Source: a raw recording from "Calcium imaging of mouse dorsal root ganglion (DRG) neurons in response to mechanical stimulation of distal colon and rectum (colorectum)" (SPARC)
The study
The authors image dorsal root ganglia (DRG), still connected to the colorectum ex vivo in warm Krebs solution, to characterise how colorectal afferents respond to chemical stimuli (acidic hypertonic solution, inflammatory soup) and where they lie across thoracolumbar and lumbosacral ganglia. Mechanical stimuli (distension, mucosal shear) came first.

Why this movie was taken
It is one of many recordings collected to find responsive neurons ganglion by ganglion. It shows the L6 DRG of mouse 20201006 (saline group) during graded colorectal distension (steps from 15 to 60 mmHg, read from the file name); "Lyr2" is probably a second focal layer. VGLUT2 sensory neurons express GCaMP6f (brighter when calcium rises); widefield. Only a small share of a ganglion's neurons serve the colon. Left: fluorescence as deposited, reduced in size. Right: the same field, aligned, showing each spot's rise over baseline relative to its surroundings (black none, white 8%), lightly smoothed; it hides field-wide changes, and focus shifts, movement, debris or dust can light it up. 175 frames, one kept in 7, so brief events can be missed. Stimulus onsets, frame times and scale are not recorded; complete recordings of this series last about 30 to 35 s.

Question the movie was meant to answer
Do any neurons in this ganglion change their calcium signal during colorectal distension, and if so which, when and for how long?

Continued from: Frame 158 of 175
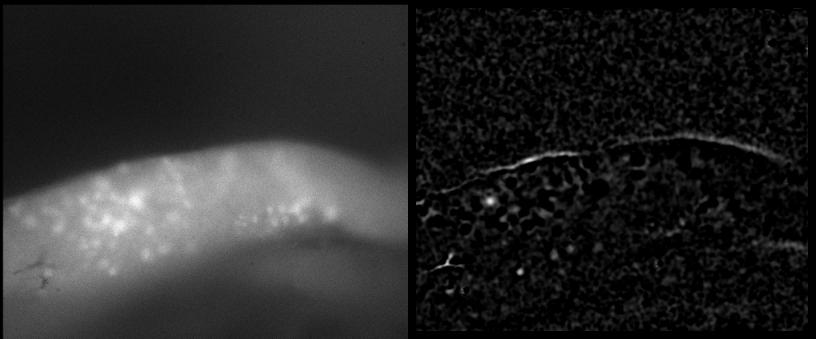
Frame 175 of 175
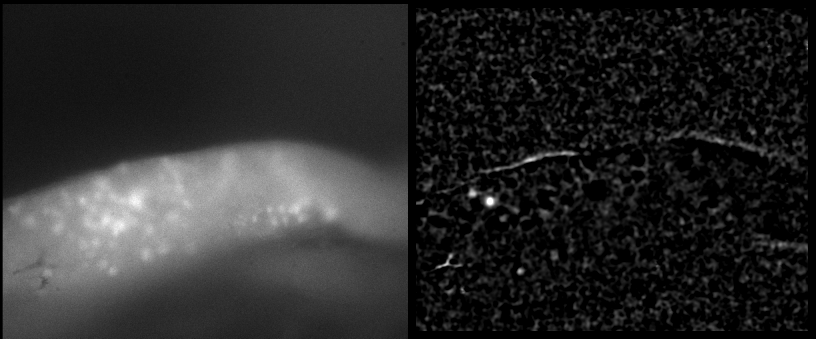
The late neuron beneath the outer border raises its calcium further, and the far-end neuron beside it, on its border side, becomes active again. The first soma holds steady through frame 164, then climbs to near the map's ceiling by 169 and stays there, about 12% up, so continued, probably faster spiking is likely. The neighbour is faint haze at 167, clear at 169 and compact from 172. Border and debris lines hardly change, and scattered light should make a halo rather than a separate spot, so both probably have real calcium rises. Gap-junction coupling through satellite glia, strengthened by colonic inflammation (PMC4602093), could link them, but the neighbour fired near frames 18 and 97 to 105 while this cell was quiet, and dye coupling of neurons was absent in healthy three-month-old mice (PMC9916822), so chance is at least as likely.

The strong neuron and tissue shifts stay absent to the end, and its fluorescence is back at its resting level. With four bouts of probably about five seconds, each starting and ending with a tissue shift, it is the best candidate for distension sensitivity. The late pair fires outside that rhythm, more like spontaneous or delayed activity.

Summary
Colorectal afferents turn stretch into spikes; spikes reaching the soma in the ganglion open calcium channels, and GCaMP6f reports the balance of entry and clearance. Times assume about 0.2 s per frame (a recording of about 35 s).

One neuron, facing the ganglion's middle, dominated. It showed four bouts, at frames 9 to 31, 41 to 64, 74 to 97 and 105 to 129 (roughly 2–6, 8–13, 15–19 and 21–26 s). Each climbed 8–16% in under about a second, held near 16–19% above rest, then decayed slowly: about half was lost between bouts, and the last tail took some five seconds or more, suggesting sustained spiking with lingering calcium.

Others fired on their own schedules. A neuron under the outer border gave brief, irregular transients of 3–5% (from frame 5 to about 130), the size of one or a few spikes; one farther toward the middle fluctuated (frames 42–104); a far-end neuron fired repeatedly (near 18, 90–105 and 167–175); one at the opposite margin was active at 97–105 and 114–137; and one beneath the outer border rose late (150–175). Most other spots followed repeated tissue shifts.

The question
Largely answered for one neuron. Its bouts start within about a frame of tissue shifts at frames 8, 40, 73 and 105 and end with shifts back at 32, 65, 97 and 130. Recordings at another focus in this ganglion and from another mouse's L1 ganglion shift at the same frames, so the shifts most likely mark timed pressure steps. Their number and length match the published protocol, 15, 30, 45 and 60 mmHg for 5 s each (PMC6513768). In the third focal layer a soma at the matching position also rises with the first two steps. Frames 12, 44, 76 and 107 show the rises; 35, 65, 99 to 103 and 131 to 135 the decays. No other neuron here kept this rhythm. Without a pressure trace the order of pressures is assumed, and displacement may contribute at the edges of each bout.

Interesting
1. The strong neuron's bouts start and end with the ganglion's shifts. Distension probably pulls the ganglion through its nerve, so the neuron might respond to traction rather than colon stretch. The association is fairly sure, the cause less so. Recording pressure and tugging the nerve without distension would separate these.

2. This afferent answers the first step and fires through all four, which would make it a low-threshold, slowly adapting type; the published scheme then needs a mucosal shear test to tell muscular from muscular-mucosal (PMC6513768). Its plateau rises only from about 16% to 19%, on leftover calcium, so its pressure coding may saturate early, or the indicator may. Randomised pressures with longer gaps, plus a calcium-insensitive reference for movement, would test it.

3. Several neurons fired without following the steps, and two adjacent ones rose together near the end (frames 150–175). Spontaneous firing, a response to pressure release, or coupling through satellite glia could explain the pair, but one of them had fired alone earlier, so coupling is only speculative. Longer unstimulated recordings, repeats and gap-junction blockers such as carbenoxolone, checked for off-target effects, would help.

